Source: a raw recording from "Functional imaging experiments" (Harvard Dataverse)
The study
Two-photon imaging of one mushroom body output neuron type per fly (MBON03, MBON04 or MBON22) in 27 tethered Drosophila, single- or group-housed, each recorded in five 5-minute trials: alone, before, during, and 1 h and 2 h after a second fly enters. The alone trial is each fly's control.

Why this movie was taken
It is trial 2 of 5 ("before") for one adult female, group-housed (inferred from the label "gro"), head-fixed on an air-supported ball; the second fly is in a waiting room, out of sight. No timed stimulus; walking is not shown. Neurites of MBON22 (MBON-calyx) express both markers. Three panels show one field: top, green, GCaMP6s (calcium); middle, GCaMP6s dF/F, black (0 or less) through purple and orange to pale yellow (1.5 or more), F0 being each pixel's 20th percentile over the movie, with dim pixels damped; bottom, magenta, tdTomato, a calcium-insensitive structural marker. Single plane, 0.386 µm/pixel, orientation unknown. 300 frames, 1.00 s apart, 0 to 300.6 s from scan start, each the mean of 8 raw frames; rigidly aligned and smoothed, edges filled by reflection. Focal drift, deformation and bleaching are uncorrected, so changes shared with tdTomato may not be calcium. The authors excluded the first minute because scan onset may affect fluorescence.

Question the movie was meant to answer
Does calcium in MBON22 neurites change over this trial, where and when, and does tdTomato change with it?

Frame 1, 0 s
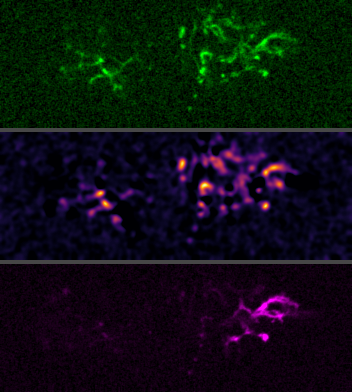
MBON22 is a mushroom body output neuron, one per hemisphere, whose dendrites, known from other work, lie in the calyx and posterior pedunculus and also in the ventral lateral horn, while its terminals reach the crepine on both sides (PMC4273437). In the calyx, projection neurons, largely olfactory, contact Kenyon cells, so the neuron should sample activity near the mushroom body's entrance. Spikes or synaptic drive admit calcium, which brightens GCaMP6s with a decay of about a second or more. This trial asks how far that calcium varies in a group-housed female while the other fly is out of sight.

The plane cuts a denser arbor of branches, loops and bouton-like swellings, and a sparser arbor apart from it; whether these are two branches or two cells, dendrites or terminals, cannot be told. GCaMP6s stands above its own low baseline in both, strongest in the swellings and the arched neurite. That could be raised calcium, but this is scan onset, within the minute the authors excluded, and unbleached indicator or a different focus would also look high. Neurites bordered by patches at or below baseline hint that the tissue sits slightly differently here than later. tdTomato is strong in only part of the denser arbor and barely present in the sparse one, probably from uneven expression or detection, so it is a weak control there. One frame cannot show whether tdTomato is elevated too.

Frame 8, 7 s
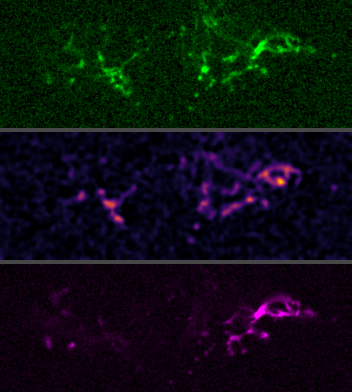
The brain moves relative to the imaging plane, and this accounts for most of what MBON22 seems to do here. By 7 s tdTomato, which ignores calcium, shows a different cut: two puncta stand out beside the sparse arbor, the root of the arched neurite is thicker and fine twigs appear below it. GCaMP6s changes shape in the same places, and swellings at the near edge of the denser arbor fade as they probably leave focus. A milder version at 2 s had largely reversed by 4 s, so the tissue shifts back and forth, perhaps from the fly's own movements. This strengthens the earlier suspicion about focus.

One change fits calcium better. From 4 to 6 s the arch rises above its level at 0 s, while tdTomato there looks similar and the upper branches stay at or below their starting level. That could be a modest, local calcium rise, but small focal differences remain possible. The drop at 7 s coincides with the shift, so it cannot be read as calcium clearance.

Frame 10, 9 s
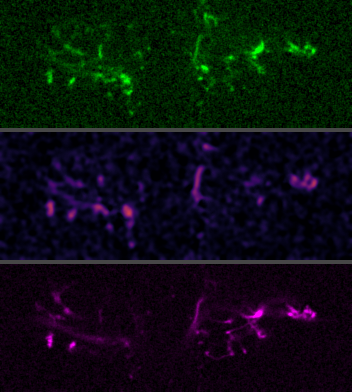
The brain keeps moving through the imaging plane, so the plane cuts MBON22 at a new level, and nothing here needs a calcium event. The shift runs one way: by 8 s the middle of the arched neurite has thinned in GCaMP6s and tdTomato alike, and by 9 s only its root and a distal cluster of loops remain. A straight neurite beside the denser arbor appears in both markers, first as a faint tdTomato trace at 8 s, as expected of a process entering focus.

Across both arbors dF/F falls close to baseline at 8 s, then rises at 9 s in different neurites. The 8 s level is probably nearer the one that set F0, so departures from it look like activity. The swelling ending the sparse arbor brightens in GCaMP6s more than in its faint tdTomato; a small calcium rise is possible there but unproven.

tdTomato now shows a long process and bright puncta in the sparse arbor, so its earlier near-absence reflected focus as well as any weak expression.

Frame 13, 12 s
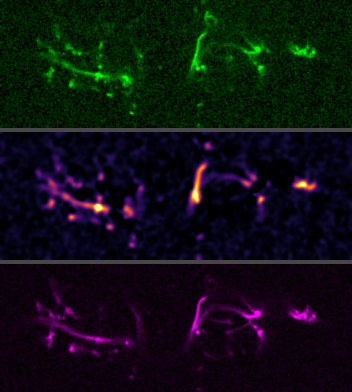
The brain makes one large step through the imaging plane and keeps moving the same way more slowly, so most of MBON22's apparent brightening again comes from neurites entering focus. The largest step falls between 9 and 10 s, when tdTomato in the straight neurite and long process about doubles. They, and a second curved neurite joining the straight one to the root of the earlier arch, sharpen together in GCaMP6s and tdTomato, while the fine twigs below them fade in tdTomato. Because these processes were probably out of focus when F0 was set, simply entering focus can give them the highest dF/F.

From 10 to 12 s both markers keep the same outline, and tdTomato in the two neurites rises by about another third, so the movement has not stopped. The branch point on the long process is the brightest dF/F site, but over these seconds it gains less than its parent gains tdTomato. GCaMP6s in the distal loops stays in proportion to their tdTomato. Neither site therefore needs a calcium rise. The swelling ending the sparse arbor does not build on its 9 s rise, weakening the case for calcium there.

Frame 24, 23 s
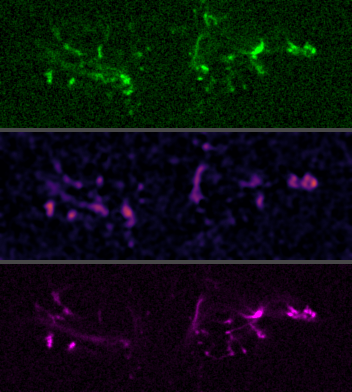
The brain slips partway back through the imaging plane, and MBON22's apparent brightness falls mainly because its large neurites leave focus. The long process and straight neurite peak at 13 to 14 s, drop sharply by 16 s in GCaMP6s and tdTomato together, hold roughly steady until 22 s, then dim by 23 s. Meanwhile fine twigs and the two puncta beside the sparse arbor return in tdTomato, resembling the 7 s cut. The twigs and the old arch's distal junction are visible in GCaMP6s yet have low dF/F, so this plane is probably nearer the one that set F0 there.

The branch point on the long process fades with its parent neurite, weakening the case for calcium there. The distal loops lose dF/F after 14 s, but they also separate into two clusters, so different membrane is sampled. Once that cut is reached, GCaMP6s relative to tdTomato rises about 10 percent in the loops and in the two distant puncta together, peaks near 20 s and eases by 23 s. Depth should not drive that ratio so similarly at two sites, so a small shared calcium rise is plausible, though scan onset could contribute. The swelling ending the sparse arbor stays raised as its parent fades; its weak tdTomato cannot distinguish sustained calcium from focus.

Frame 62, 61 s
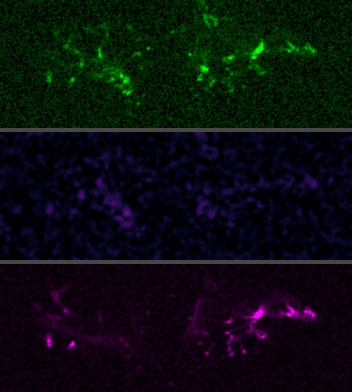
The brain moves back and forth through the imaging plane and makes one strong excursion just before 61 s, while a slower GCaMP6s decline that tdTomato does not share runs underneath. The straight neurite and long process strengthen in both markers at 35 to 37 s, weaken by 42 s, fade by 54 s as the denser arbor's twigs sharpen, then return sharply at 57 to 60 s. At 59 s they are brighter than at any time since 15 s, and within 2 s they are gone. The branch point peaks with its parent at 35 and 59 s, so both peaks are probably focus.

The slow change fits MBON22 physiology better. In the distal loops and in the two puncta beside the sparse arbor, GCaMP6s falls by nearly 30 percent relative to tdTomato between 23 and 61 s, almost identically in both places. Falling calcium in one cell reaching both arbors would do this; faster GCaMP6s bleaching or the scan-onset effect also could. The swellings at the near edge of the denser arbor, rich in GCaMP6s but poor in tdTomato, do not fall with them, so bleaching alone would have to be uneven. At 61 s dF/F is near zero although much of the arbor is visible; low dF/F does not mean MBON22 is silent.

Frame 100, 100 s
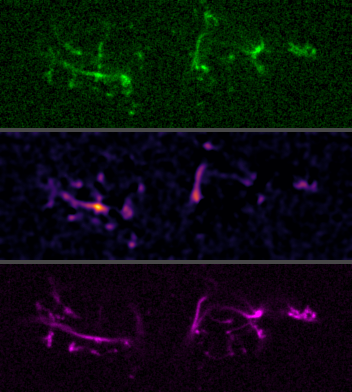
MBON22 gives its first data outside the excluded scan-onset minute, and its large apparent activity still follows the brain's shifts through the imaging plane. The long process and straight neurite enter focus in GCaMP6s and tdTomato together at about 68, 75, 81, 89 and 100 s, so the brain is making brief, repeated excursions some 6 to 11 s apart. Between them, near 61, 73, 80 and 86 s, it returns to the twig cut and dF/F is low across most of both arbors. The last excursion, at 97 to 100 s, is the largest since 59 s: the curved neurite reappears in both markers and the twigs fade in tdTomato. The branch point peaks with its parent each time.

A smaller signal does not follow depth alone. GCaMP6s relative to tdTomato rises and falls together in the distal loops and the two puncta. At 68 and 75 s tdTomato shows nearly the same cut, yet this ratio is about a quarter lower at 75 s in both places, then recovers by 77 to 78 s. That recovery excludes bleaching, and a shared calcium fluctuation of this size is plausible. The swelling ending the sparse arbor is at least as bright at 67 s as at 100 s, which favours different membrane in focus.

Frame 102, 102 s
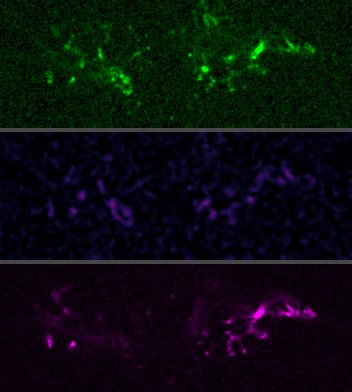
The brain slips quickly back through the imaging plane, so the large MBON22 neurites that looked active at 100 s leave focus rather than fall silent. Within one second the long process, its branch point and the straight neurite nearly vanish from GCaMP6s and tdTomato alike. GCaMP6s usually needs a second or more to decay, and calcium clearance would not dim tdTomato, so the 100 s peak was mainly an effect of depth. The denser arbor's fine twigs and the two puncta sharpen in tdTomato at the same time. At 101 s the denser arbor sits near its F0.

By 102 s a smaller step in the same direction probably continues: tdTomato begins to show the arch between its distal junction and the loops, and weak dF/F appears along the arch and twigs. That needs no calcium rise.

The swelling ending the sparse arbor keeps modest dF/F and resolves into a ring of small varicosities as its parent disappears. It probably lies at a different depth; sustained calcium is possible, but its tdTomato is too faint to tell.

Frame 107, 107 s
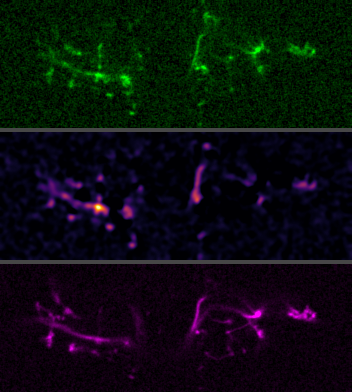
MBON22 gives a short, nearly steady look at one cut, then the brain returns in two quick steps to nearly the 100 s cut. From 102 to 104 s tdTomato holds its shape and dF/F stays modest, but not flat: GCaMP6s in the distal loops, the fine twigs and the two puncta creeps up together by about 15 percent while their tdTomato is nearly unchanged, and most of this is lost by 105 s. A small calcium rise shared by these processes is plausible. The near-edge swellings and the swelling ending the sparse arbor do not join it.

By 105 s the long process and straight neurite enter focus in GCaMP6s and tdTomato together, while the arch and most of the denser arbor's fine twigs fade. After a pause at 106 s, both neurites strengthen again at 107 s in both markers, and the curved neurite reappears in tdTomato. Such repeated, reversible steps fit movement of the brain, perhaps with the fly's own movements.

The branch point has the highest dF/F at 107 s, but rises with its parent again; a small local calcium contribution cannot be excluded. The swelling ending the sparse arbor changes from a ring to a compact body as its dF/F jumps at 105 s, favouring different membrane in focus over a calcium event.

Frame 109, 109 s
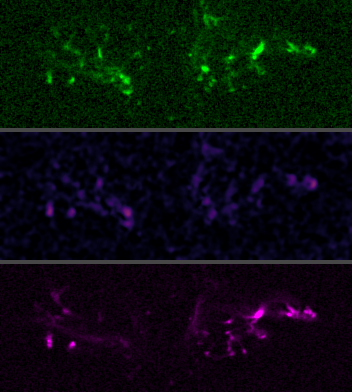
The brain slips back again through the imaging plane, more gradually than at 101 s, and MBON22's large neurites lose their apparent activity as they leave focus. The long process and straight neurite dim at 108 s and are only faint traces by 109 s, in GCaMP6s and tdTomato alike. This decline is slow enough for GCaMP6s decay to be possible, but calcium clearance would not dim tdTomato. Meanwhile the two puncta become more compact, some of the denser arbor's fine twigs and beads sharpen in tdTomato, and the arch's distal junction brightens in both markers with only weak dF/F.

The branch point, the hottest site at 107 s, falls with its parent to near baseline, which again argues against a separate calcium event there. The two puncta and the swelling ending the sparse arbor keep modest dF/F, but the swelling splits into two lobes and the distal loops into two clusters, so different membrane is probably being sampled. Small local calcium changes remain possible.

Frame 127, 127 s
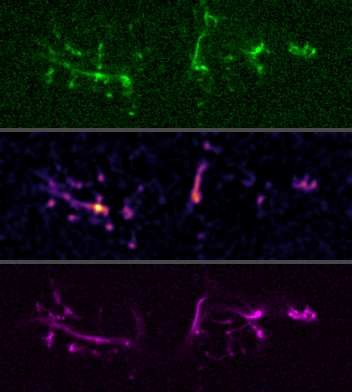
The brain flips back and forth between two depths about every 6 s, and MBON22 looks active only in the cut that holds its large neurites. At 115, 121 and 127 s the long process and straight neurite are sharp in GCaMP6s and tdTomato; at 112, 118 and 124 s both nearly vanish from both markers, while the denser arbor's beaded twigs return in tdTomato. The regular spacing suggests a repeated action, probably fly movement or muscle contraction, though nothing here shows its cause.

The returns make a useful control. Visits to the twig cut give similarly low dF/F, so calcium there probably varies little between them. The swelling ending the sparse arbor is a ring in that cut and a compact body in the other, confirming that different membrane is sampled.

The branch point is brighter in dF/F on each return, highest at 127 s, whereas tdTomato along its parent changes little from 121 s. A small local calcium rise is possible, but so is slightly better focus.

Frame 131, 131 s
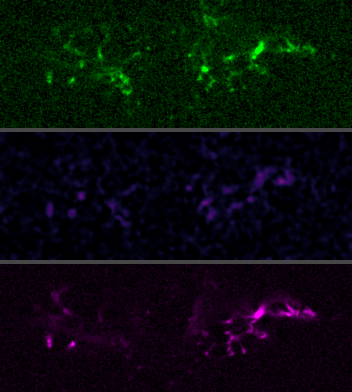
The brain slides through the imaging plane over about 4 s rather than flipping, carrying MBON22's large neurites out of focus. The long process and straight neurite dim from 128 s and are barely traceable by 130 to 131 s, in GCaMP6s and tdTomato together. The denser arbor's twigs sharpen instead, and by 131 s the arch joins its distal junction to the loops in both markers with only weak dF/F, much as at 102 s.

The branch point loses most of its 127 s peak as its parent fades. It remains a small spot at 129 s, so lingering calcium is possible, but a thicker junction would also stay in focus longer. The swelling ending the sparse arbor is strongest around 128 s and then breaks into small varicosities, which fits focus passing through it. The two puncta gain dF/F from 127 to 129 s and lose a little by 131 s, but GCaMP6s relative to their tdTomato is no lower at 131 s than at 127 s. Their small dip therefore needs no calcium fall.

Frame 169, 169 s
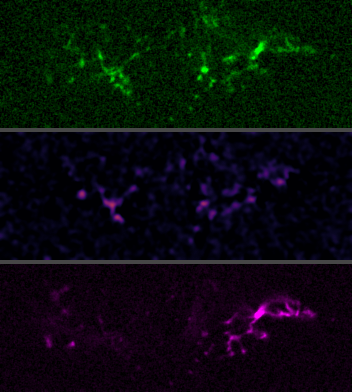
The brain keeps carrying MBON22 through the imaging plane, with visits to all three cuts before it settles on the arch cut at 168 to 169 s. The long process and straight neurite enter focus in GCaMP6s and tdTomato at 135 s and again at 157 s, each for a second or two. At 147 s the move is the other way: the arch becomes more complete in tdTomato, the two puncta fade and dF/F picks out the sparse arbor's Y-shaped neurite. In between, tdTomato shows the twig cut and dF/F is low.

The swelling ending the sparse arbor is brightest near 135, 150 and 157 s, always as the large neurites approach focus, and its GCaMP6s is what the same cut gives at other times. It offers no evidence of local calcium.

A shared dip fits calcium better. From 154 to 158 s GCaMP6s in the distal loops and the two puncta is 10 to 30 percent below its usual level for the same tdTomato cut, and the twigs dip with them; the loops recover by 160 s. At 169 s the arch stands complete in tdTomato, much as at scan start, and the Y-shaped neurite has the highest dF/F, most simply by entering focus.

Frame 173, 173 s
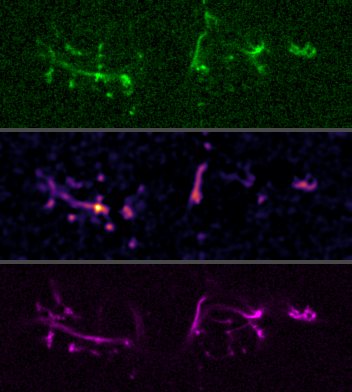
The brain sweeps MBON22 back through the imaging plane in about 3 s, from the arch cut, past the twig cut, to the large neurites. At 170 s little has changed; by 171 s the Y-shaped neurite is breaking up, and by 172 s the arch is fading while the long process and straight neurite appear faintly in tdTomato. Both then sharpen in GCaMP6s and tdTomato at 173 s. The same order appeared in the first 10 s, which suggests these cuts lie in sequence along one path of movement.

dF/F falls almost to baseline midway, at 171 to 172 s, and is raised at both ends. That is expected if F0 was set near the twig cut, and does not require two calcium events.

The branch point again peaks with its parent, more strongly than tdTomato there. A beaded side neurite meets it, clear in GCaMP6s but barely visible in tdTomato, so extra membrane entering focus could account for the excess; local calcium remains possible.

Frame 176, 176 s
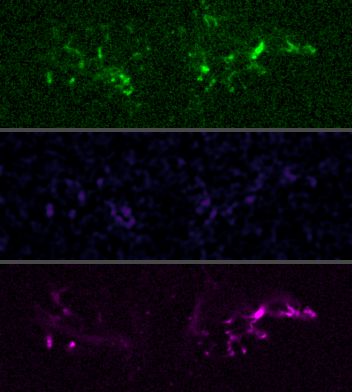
The brain drifts MBON22's large neurites slowly out of focus for about 2 s, then steps abruptly back to the twig cut. From 173 to 175 s the long process and straight neurite dim in GCaMP6s and tdTomato while largely keeping their outlines. By 176 s both are only faint haze in tdTomato, the denser arbor's twigs are sharp and the distal loops have again split into two clusters. dF/F returns close to baseline across both arbors even though the arch's distal junction is bright in both markers, as on earlier visits, so calcium there was probably similar.

The branch point loses much of its 173 s peak by 174 s, while its parent's tdTomato dims only modestly. Falling local calcium is possible, but nearby beads of the sparse arbor fade too, so side membrane leaving focus explains it as well. The swelling ending the sparse arbor holds its dF/F better through 175 s, then opens into its ring as the cut changes, so it gives no clear evidence of separate calcium.

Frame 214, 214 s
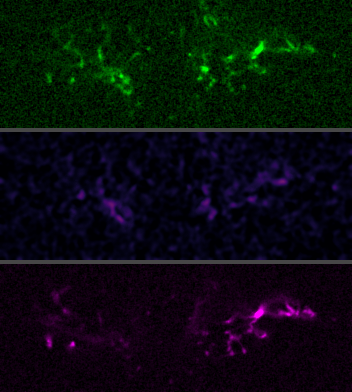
The brain swings MBON22 between the arch cut and partway toward the large neurites, passing through the twig cut each time. The arch becomes more complete in tdTomato at 179 to 181, 194 to 195, 201 to 204 and 209 to 213 s, and each time the two puncta fade while the sparse arbor's Y-shaped neurite and the distal loops gain dF/F. At 183, 189 and 196 to 198 s the plane moves the other way: the puncta brighten and the long process and straight neurite show faintly in both markers, without reaching full focus. By 214 s the plane has left the arch cut again.

MBON22's apparent activity therefore comes and goes with depth. The Y-shaped neurite is almost invisible in tdTomato, so it has no marker of its own, but its GCaMP6s is about the same on every visit to a given cut. That argues against calcium events there and in the near-edge and terminal swellings. The distal loops and twigs vary by roughly 10 percent beyond what depth predicts, usually together with the puncta, as a small shared calcium fluctuation would. No larger event separates from movement in this interval.

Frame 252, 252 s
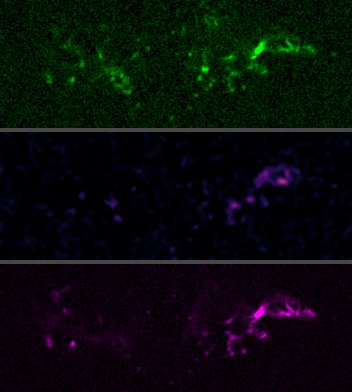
MBON22 shows its clearest calcium change of the trial so far: between 243 and 249 s GCaMP6s falls in one set of processes and rises in another, while tdTomato shows cuts the plane has visited before. Up to 243 s depth dominates: the large neurites enter focus at 215 s, then the brain alternates between the twig and arch cuts, with the arch complete at 219 to 220, 225 to 227, 230 to 234 and 237 to 241 s.

From 243 to 248 s the near-edge swellings, the branches above them, the swelling ending the sparse arbor and the Y-shaped neurite lose about 30 percent of their GCaMP6s and stay low. All are poor in tdTomato and lie in both arbors. The distal loops and the two puncta, rich in tdTomato, dip at 241 s, then recover and climb to about a quarter above their usual level for the same cut, with a weaker rise in the twigs. The high dF/F along the loops at 252 s is part of this, helped by a slight move toward the arch.

Opposite changes in interleaved processes cannot come from bleaching, laser power or one shift in depth. The field's dark background also drops in both channels, which lowers dF/F everywhere but cannot make the loops brighten. Two cells, or two compartments of one, probably changed calcium in opposite directions.

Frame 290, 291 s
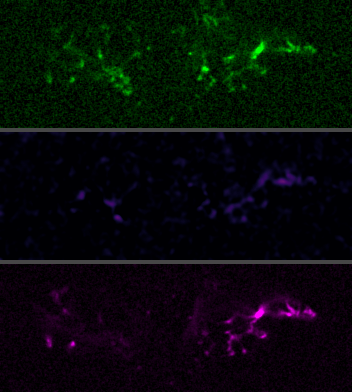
MBON22's opposite calcium shifts persist and then relax, while the brain goes on moving underneath them. The swellings and Y-shaped neurite that dimmed earlier stay 20 to 35 percent low until about 258 s, recover roughly half of the loss by 262 to 264 s, then hold a little below their old level. The distal loops and two puncta are highest relative to tdTomato at about 254 to 255 s and decline slowly and unevenly, returning close to their usual level by 291 s. The quick partial recovery in one set and slow decline in the other do not look like bleaching, which would not reverse. Lasting changes in synaptic drive to two cells, or two compartments, could produce them.

The large neurites enter focus at 254, 271 and 281 s in GCaMP6s and tdTomato together, so their dF/F needs no calcium event. Between these the arch cut returns at 260, 268, 274 to 278 and 285 s, each time with dF/F in the arch, loops, beaded twigs and Y-shaped neurite. The hot spot beneath the loops recurs with the arch, so that local pattern follows depth, even though the loops as a whole are brighter than the same cut gave before 240 s.

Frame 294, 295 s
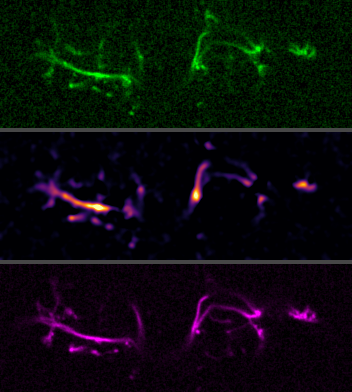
The brain makes a last large sweep through the imaging plane, and MBON22's strongest dF/F for many seconds comes from its large neurites entering focus. It first moves slightly toward the arch cut: at 292 to 293 s the arch is more complete in tdTomato, the two puncta fade, and dF/F rises modestly in the Y-shaped neurite and distal loops. It then reverses. At 294 s the long process and straight neurite are faint traces in tdTomato while dF/F is nearly flat, and by 295 s both are sharp in both markers as the arch and most twigs disappear. This repeats the 170 to 173 s order, supporting cuts in sequence along one path of movement.

dF/F peaks at the branch point and low on the straight neurite, more unevenly than tdTomato. GCaMP6s shows a side neurite or small swellings there that tdTomato barely shows, so extra membrane could explain the peaks; local calcium cannot be excluded.

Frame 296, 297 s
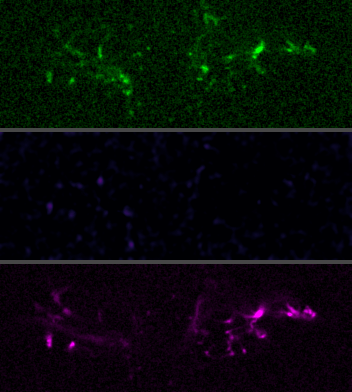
The brain slips back to the twig cut in about 2 s, and most of MBON22's apparent activity disappears as its large neurites leave focus. Most of the change comes by 296 s, when the long process and straight neurite dim sharply in GCaMP6s and tdTomato together. By 297 s both are only blurred haze in tdTomato, while the two puncta are compact and the denser arbor's twigs are sharp.

Depth is not the whole story at 297 s. tdTomato matches earlier twig cuts, but GCaMP6s is dimmer than they gave. The near-edge and terminal swellings are 20 to 30 percent below the level that cut gave up to 240 s, and most of that drop has come since 296 s. The distal loops and two puncta are about 10 percent below theirs after matching it at 296 s. Because both sets of processes fall together within a second or two, calcium is probably dropping across the labelled neurites; bleaching is too slow, and the field's background holds steady. The branch point leaves weak spots at 296 s that vanish by 297 s, most simply as its parent leaves focus. The flat dF/F here therefore reflects both the cut and lower GCaMP6s.

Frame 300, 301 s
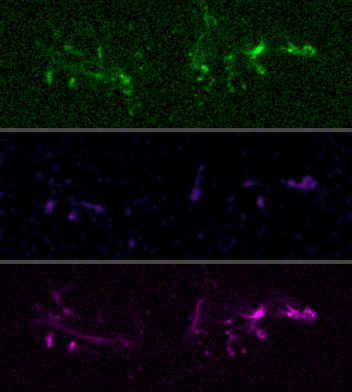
MBON22's GCaMP6s keeps falling while the brain rests near the twig cut, reaching its lowest level of the trial for that cut at about 299 s, then partly rebounds in the last second or two. From 297 to 299 s tdTomato holds its strength, yet the near-edge and terminal swellings sink to 35 to 45 percent below the level this cut gave up to 240 s, and the loops and two puncta to 20 to 30 percent below. The near-black dF/F is therefore a real drop in both arbors, most simply falling calcium.

At 301 s the plane makes another partial step toward the large neurites: the long process and straight neurite sharpen in GCaMP6s and tdTomato together, so their modest dF/F needs no calcium event. The distal loops and puncta recover more than that step predicts, while the swellings poor in tdTomato stay low. A calcium rebound in the first set is plausible, but the loops also fuse into one body, and the recording ends before it can be followed.

Over this trial most of MBON22's large apparent activity follows depth. The changes after 243 s and in these last seconds do not, and are the best evidence for calcium.

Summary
MBON22's dendrites, known from other work to lie in the calyx, pedunculus and lateral horn (PMC4273437), should sample input to the mushroom body. Calcium entering with spikes or synaptic drive would brighten GCaMP6s, while tdTomato would stay steady. Two things happen here. First, the brain moves through the imaging plane along what looks like one path, through the arch cut (0, 147, 169, 195, 219 to 220, 237 to 241 s), the twig cut (61, 118, 176, 297 to 299 s) and the large-neurite cut (10 to 15, 59, 100, 107, 115, 121, 127, 135, 157, 173, 215, 254, 295 s). Each cut brings different neurites into focus, and those poorly focused when F0 was set look active. Second, when the same cut is compared over time, GCaMP6s changes that tdTomato does not share remain. The distal loops, twigs and two puncta, rich in tdTomato, decline over the first minute, fluctuate together, and rise after 243 s. The near-edge and terminal swellings and Y-shaped neurite, poor in tdTomato, stay steady and then fall about 30 percent at 243 to 248 s, recovering partly by 264 s. Both sets drop at 297 to 299 s.

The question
Calcium very probably changes, but it is not the largest signal. The biggest dF/F events, in the long process, straight neurite and branch point, rise and fall with tdTomato and are mainly focus. The best calcium evidence is the shift at 243 to 249 s, when two interleaved sets of processes change in opposite directions across both arbors at matched tdTomato, and the joint fall at 297 to 299 s. Smaller shared fluctuations of roughly 10 to 25 percent in loops and puncta (for example 75, 104 and 154 to 158 s) are likely calcium too. Early decline may include bleaching or scan onset. The field's dark background also dropped at 243 to 247 s in both channels, so something external may have changed then. Bleaching is uncorrected, and one trial cannot show a social effect.

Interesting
1. The two sets of processes lie in both arbors, differ in tdTomato and moved oppositely after 243 s. They could be the left and right MBON22, since each is known to send terminals to the crepine on both sides (PMC4273437), or two compartments of one cell. The separation is well supported, the identity a guess. Single-cell labelling, or silencing one side during imaging, could test it.

2. GCaMP6s relative to tdTomato rises and falls almost identically in the distal loops and the distant puncta, over a few seconds or longer. This could be one cell's spiking or shared synaptic drive. A link to calcium is fairly likely, its source unknown. Fast volumetric imaging could test it, alongside flies carrying calcium-insensitive GFP instead of GCaMP6s.

3. The brain makes excursions to the large neurites about every 6 to 11 s from 68 to 135 s, then less often. This could follow bouts of walking, struggling or muscle contraction. The movement is well supported, its cause a guess. Synchronised video of the legs and proboscis, or muscle paralysis, could test it.

